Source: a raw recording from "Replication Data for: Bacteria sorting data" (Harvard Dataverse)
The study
Group A Streptococcus is carried by flow through a deterministic lateral displacement (DLD) device (device 1), a microfluidic pillar array that sorts particles by effective size. The deposit holds videos and images from inside the device and in batch.

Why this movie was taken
It is one of several short clips of passages along pillar rows; others show two outlets and an outlet reservoir. The authors cropped it to about two rows; their label suggests the section with the first critical diameter (inferred). Flow runs left to right. Large fixed circles are pillars; small moving objects are bacteria or clusters (inferred). The species is non-motile, so movement is passive; whether the cells were alive is not recorded. No fluorescent marker or stimulus is recorded. Top: transmitted light (brightfield, inferred), 40X by file name. Bottom: the same frames, lightly smoothed, with static background and pillar vibration subtracted; mid-grey is no change, dark and bright are optical contrast, faint pillar outlines are artefacts. Shown are 256 frames, every second one of 511, from a JPEG-compressed source. Strain, flow rate, pixel size and true frame interval are unknown; outlet videos from that session ran at 150-200 frames/s.

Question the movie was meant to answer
What path, if any, do bacteria or clusters take relative to the pillar rows, and do their position, orientation or shape change on the way?

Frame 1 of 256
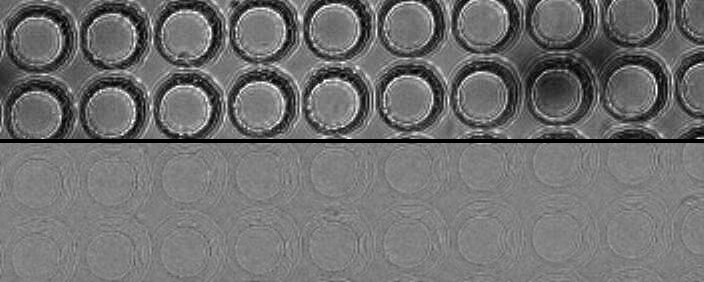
Group A Streptococcus (*S. pyogenes*) is a roughly 1 µm coccus that divides in successive parallel planes, and daughters that stay joined build pairs and chains, which can tangle into clusters. The species has no flagella, so any bacterium here is cargo: the fluid carries it, and shear turns it. In a DLD array, the pillar rows are slightly tilted to the flow, here climbing by about one pillar spacing in 24 if the flow runs straight along the view. A particle of small effective size follows its streamline and periodically slips between pillars into the neighbouring lane (zigzag), whereas one above the critical diameter is pushed off its streamline at each pillar and tracks the tilted row (bump) [PMC7770818]. A chain complicates this, because its effective size depends on whether it travels lengthwise, tumbles or bends, so growth habit could decide its route. The movie tests which path such bodies take and whether they reorient or deform.

At this moment no body can be recognised with confidence, but the lanes are not clearly empty. One faint, compact dark spot lies above the fifth lower-row pillar, and a faint arc lies over the last pillar at the downstream end. Either could be an out-of-focus coccus or short chain, or residue of the pillars themselves; a single frame cannot show whether it moves. The dark smudges near the downstream pillars vanish on subtraction, so they are stationary, probably out-of-focus material rather than cells in transit. No path can be assigned yet.

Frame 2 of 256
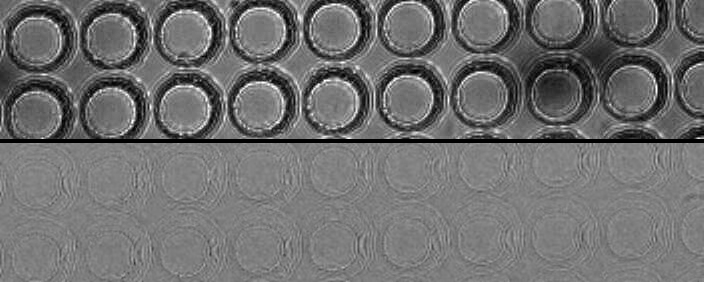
No bacterium or cluster can yet be identified in these lanes, though the faint candidates keep the question open. The arc over the last pillar has shifted slightly downstream, as a faint body being carried out would, while the spot above the fifth lower-row pillar cannot be picked out. The main difference from the previous frame is a slightly stronger residue along the downstream edges of all the pillars at once, which is what a tiny shared shift of the device leaves after subtraction, and which could hide a weak spot. The smudges near the downstream pillars have stayed put, which supports reading them as fixed material rather than cells in transit.

An interval this short cannot separate cell-free fluid from dim cargo. A single cell of about 1 µm, out of focus or moving fast, might not rise above the residue and compression noise. Path and orientation therefore remain untested.

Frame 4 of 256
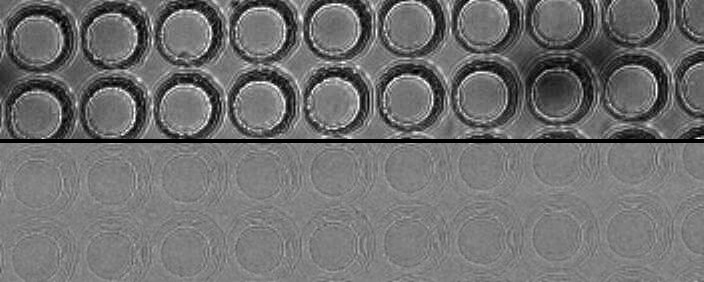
Flow may now be carrying a faint body past the fifth lower-row pillar. Near the middle of the interval, when the pillar residue almost vanishes, a weak dark mark lies on that pillar's downstream shoulder, a little downstream of the spot seen above the pillar in the first frame. It is still there as the residue returns. A coccus or short chain lying out of focus could look like this, but the mark is barely above the noise and its shape cannot be read.

The arc at the downstream end moves on and has faded by the end, which fits a faint body leaving the view. The residue itself fades and returns faintly around every pillar together, which is device vibration rather than cargo. No large or sharply focused cluster is present, so bump, zigzag and tumbling all remain untested.

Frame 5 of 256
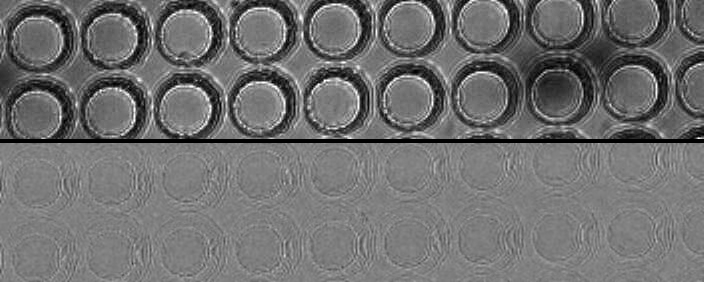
The faint candidate has moved a little farther downstream, off the shoulder of the fifth lower-row pillar and toward the wide space beyond it. Small steps in one direction, frame after frame, are what passive cargo should show and what fixed material should not, so a dim coccus or short chain is becoming the likelier reading.

Around it the residue strengthens as paired light and dark arcs on the downstream sides of pillars in both rows together, which is a small shared shift of the device. These arcs partly cover the candidate, so its outline and orientation cannot be judged. A sizeable, well-focused cluster would still stand out in the open lane and none does. How *S. pyogenes* is sorted remains untested.

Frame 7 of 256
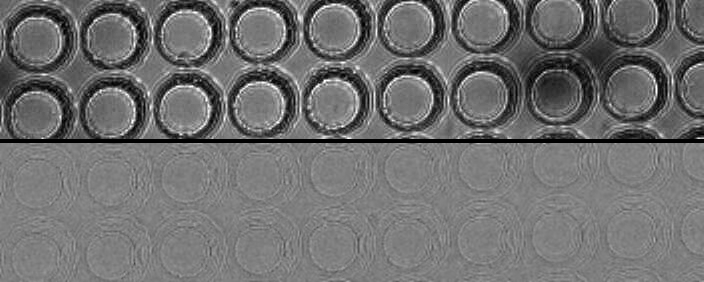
A faint body is probably in transit: a compact dark spot now lies in the wide space between the fifth and sixth lower-row pillars. It stands out best when the pillar residue is weakest, then is almost lost as the residue returns around both rows together, which is device vibration. Since the first frame it has advanced by about half a pillar spacing, always downstream, and has sunk slightly as it left the pillar's shoulder.

This is how a non-motile coccus or short chain should travel, carried through the constriction above the pillar and released into the wider fluid beyond. Its weak contrast suggests that it lies out of the focal plane or is small. It has passed only one pillar, so it cannot yet separate bump from zigzag, and its shape and orientation remain unreadable.

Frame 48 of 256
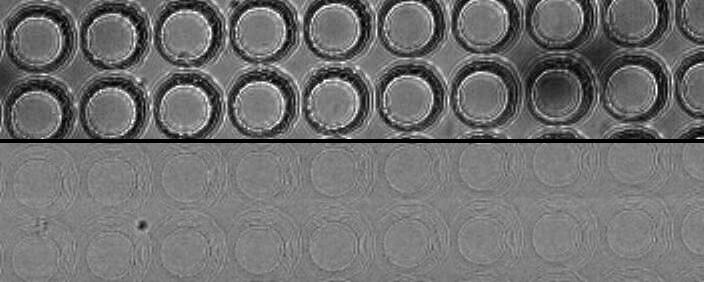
Clear cargo has now arrived: two compact bodies, probably cocci, short chains or small clusters of *S. pyogenes*, enter one after the other, at about frames 10 and 34, and travel downstream in the same lane about 1.3 pillar spacings apart. Far ahead of them, the earlier faint body has been carried on to the space before the ninth lower-row pillar, so it was real cargo too.

Over the last few frames the leader of the clear pair slows as it leaves the constriction beside the second pillar of the lower row, while the follower speeds up as it enters the constriction at the first. Passive bodies should behave this way, because the same flow squeezed through a narrower opening runs faster. The follower rises over the shoulder of its pillar, whereas the leader, already past its own, sinks slightly toward the lower row. Both could simply be following streamlines, and so few pillars cannot separate bump from zigzag.

The leader consolidates into a round, dark spot. The follower changes from a compact bright-and-dark pair to a diagonal, then upright, patchy form, as a short chain turned by wall shear might, though focus or the pillar's optical edge could also cause this.

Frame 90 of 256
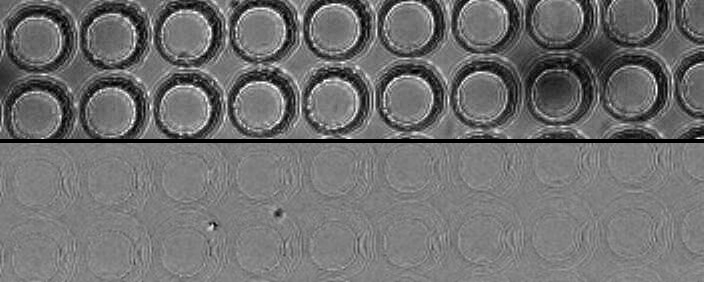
The two clear bodies have each been carried past two more pillars in the same lane, as continuous tracks show. Their separation has shrunk from about 1.3 to 0.9 pillar spacings, and the gain is real: the follower reached the second pillar about 26 frames after the leader but the third only 21 frames after it. The leader is slower although it rides farther from the lower row in the wide spaces, so it may lie nearer the floor or roof, where flow is slower.

The follower slows and sinks after clearing the third pillar's shoulder, as the leader did earlier. Its contrast goes from patchy to diagonal to a compact bright-and-dark pair, consistent with a tumbling short chain; the leader stays a rounder dark spot.

The array also carries dimmer cargo. The faint body ahead leaves the view at about frame 77, and another weak trace probably enters behind the pair near frame 85.

No body has slipped below the row, which fits bump mode. With this shallow tilt, however, a zigzagging particle might pass about 24 pillars before switching lanes.

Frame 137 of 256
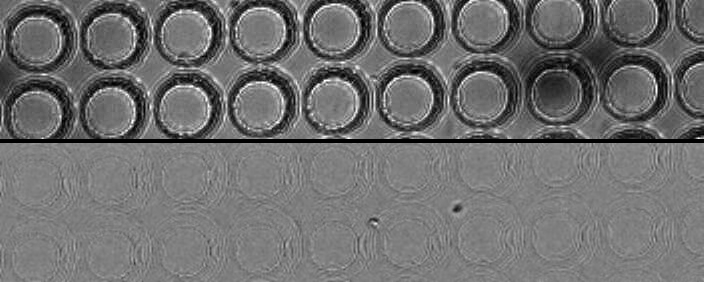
Flow has carried both bodies past two more lower-row pillars, and each now crosses the wide space between pillars at well below its average speed for the interval, as passive cargo should where the fluid spreads out. The follower sinks a little and levels off, while the leader, farther through its space, begins rising toward the next pillar's shoulder. Their separation has widened from about 0.9 to 1.1 pillar spacings, but mostly through squeeze-and-release phase: at the third, fourth and fifth pillars the follower arrives a steady 21–22 frames after the leader.

The leader looks slightly elongated and oblique here, as it does in the preceding wide spaces. It may be a pair or short chain that keeps realigning, but the weak elongation could also be optical. The follower goes from patchy to a bright-and-dark pair whose axis turns, consistent with tumbling, though focus could contribute.

Each time they cross above a pillar, both bodies are about half a pillar spacing above the row's line of centres, and the leader shows no drift toward it. That fits tracking the row, although a slow zigzag is not excluded. A third, much fainter trace probably follows them about one spacing behind.

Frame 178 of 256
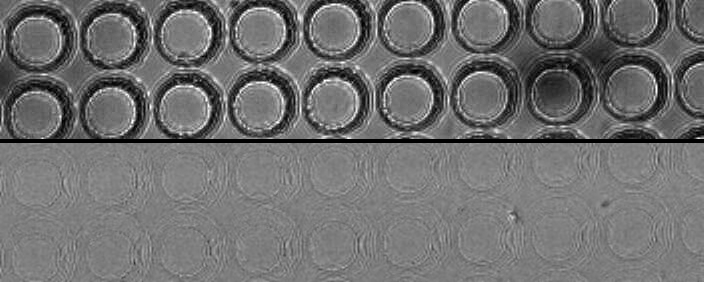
Flow has carried both bodies along about two more lower-row pillars, and each is back at nearly the same phase of its passage between pillars. At matched positions both have risen about as much as the row, so neither is drifting toward it. Tracking the row fits bump mode, but a slow zigzag remains possible over so few pillars.

Their separation has widened from about 1.1 to 1.2 pillar spacings. Here the leader truly pulls ahead, since the follower's delay grows from about 21 frames at the fifth pillar to 28 at the seventh. This weakens my suggestion that the leader rides in slower fluid.

The follower again slows and sinks after its pillar's shoulder, passing from patchy to banded to a compact bright-and-dark pair. The leader fades because it is crossing the shaded region of fixed material, where less light passes; the loss need not mean a change in depth, size or shape. It again looks oblique in the wide space, as it did at the same phase before. Extensional flow might align a short chain there, but the pillars' optics would recur just as regularly.

A further faint body enters upstream at about frame 165 and has passed the first pillar by the end.

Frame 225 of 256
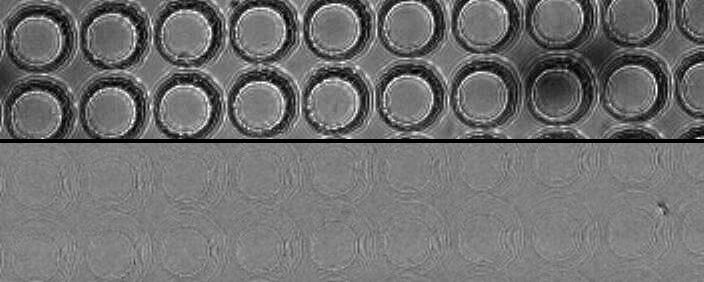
Flow carries the leader out past the tenth pillar at about frame 205, and the follower past two more lower-row pillars.

The follower again releases from a constriction. Over the last few frames its advance falls to roughly half as it crosses the ninth pillar's downstream shoulder, and it sinks toward the row, as expected for a passive body where the channel widens. Compared with two pillars earlier, at almost the same phase, it has risen about as much as the row or slightly more. Since frame 48 it has passed eight pillars without dropping below the row, which favours bump mode, but its switch could still lie beyond this view.

The follower looks mostly bright while crossing the shaded material, then goes from an upright, banded form to an oblique dark body angled along its descending path, consistent with a short chain being turned. Because the banding recurs at each shoulder, I now think pillar optics cause much of it, weakening my earlier evidence for tumbling.

Meanwhile the faint body that entered near frame 165 travels about three and a half pillar spacings to just beyond the fifth pillar, roughly one and a half times as fast as the clear pair. It may ride nearer mid-depth, where flow is fastest, and outside the focal plane.

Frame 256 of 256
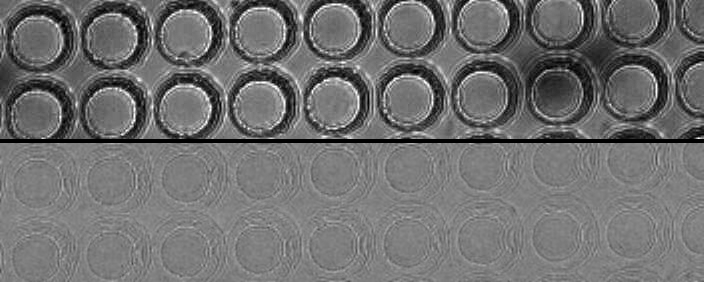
Flow carries the follower past the ninth pillar's wide space, up the shoulder of the tenth and out of view at about frame 242, still above the lower row. It slows and sinks in the wide space and speeds up again into the last constriction, repeating the pattern at every earlier pillar.

The lane is not left empty. The faint body that entered near frame 165 passes two more pillars and at the end lies on the seventh lower-row pillar's downstream shoulder. It is lost at times among the pillar residue, but its steady downstream progress through seven pillars marks it as cargo, perhaps an out-of-focus coccus or short chain. At each pillar top it passes near the middle of the constriction, as the clear pair did.

The answer is therefore passive carriage, faster through constrictions, with no tracked body dropping below the lower row. That favours bump mode without excluding a slow zigzag. Reorientation is plausible for the follower, while deformation cannot be separated from tumbling, focus and pillar optics.

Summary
*S. pyogenes* cannot swim, so the fluid carries its cocci and chains. In a DLD array, a small body slips between pillars periodically, while one above the critical size is displaced along the tilted row [PMC7770818]. Because a chain can tumble or bend, growth habit may affect its route.

Two clear bodies, probably bacteria, short chains or clusters, entered one lane at about frames 10 and 34 and left at about frames 205 and 242. Both ran two to three times faster above each pillar than in the wide spaces, and stayed above the lower row. Fainter cargo used the same lane: one body passed from the fifth pillar at frame 1 to the exit near frame 77 (the faint kymograph trace near frame 20), another from the entrance near frame 165 to the seventh pillar at the end, and a weaker one probably followed the clear pair from about frame 85. The lane was thus never shown to be empty. True times are unknown.

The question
The movie answers it partly. Path is the best supported: above all nine pillars, the leader's height over the row stays constant to about 1% of a pillar spacing, and the follower's shows no trend. If the mean flow runs straight along the view, a zigzagging body should have lost ground to the row, so bump mode is favoured. It is not proven, because the flow direction was not measured, a lane switch might need about 24 pillars, and the faint body of frames 165–256 tracked the row as well: either all were displaced or the local flow follows the rows. Position oscillates with each pillar. Reorientation is plausible for the follower, but its banding and the leader's slight oblique elongation recur in most gaps, so shape change cannot be separated from tumbling, focus and pillar optics. The leader's fading near frames 148–184 matches shading by fixed material.

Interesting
1. The two clear bodies arrived together and stayed about 0.9–1.7 pillar spacings apart, with a delay at each pillar that fell from 26 to 21 frames and then rose to 33. They could be fragments of one chain or cluster broken upstream, or chance neighbours. Confidence is high for the pairing, low for the cause. Arrival-interval statistics, upstream imaging and gently dispersed cultures would test this.

2. Both clear bodies cross near the middle of each constriction, but in the wide spaces the follower sinks closer to the row and shows a bright part beside dark parts, while the leader stays dark. They may differ in chain length, orientation or depth. Confidence is moderate for the difference, low for the cause. Fluorescently labelled cells imaged at several depths, with chain length measured, would separate these.

3. The two best-tracked faint bodies travelled about 1.3 and 1.6 times as fast as the clear pair along a similar path. They may ride nearer mid-depth, out of focus, where flow is fastest, or be smaller. Confidence is high for the speeds, low for the cause. Imaging beads of known size at several focal depths would show whether depth alone produces it.

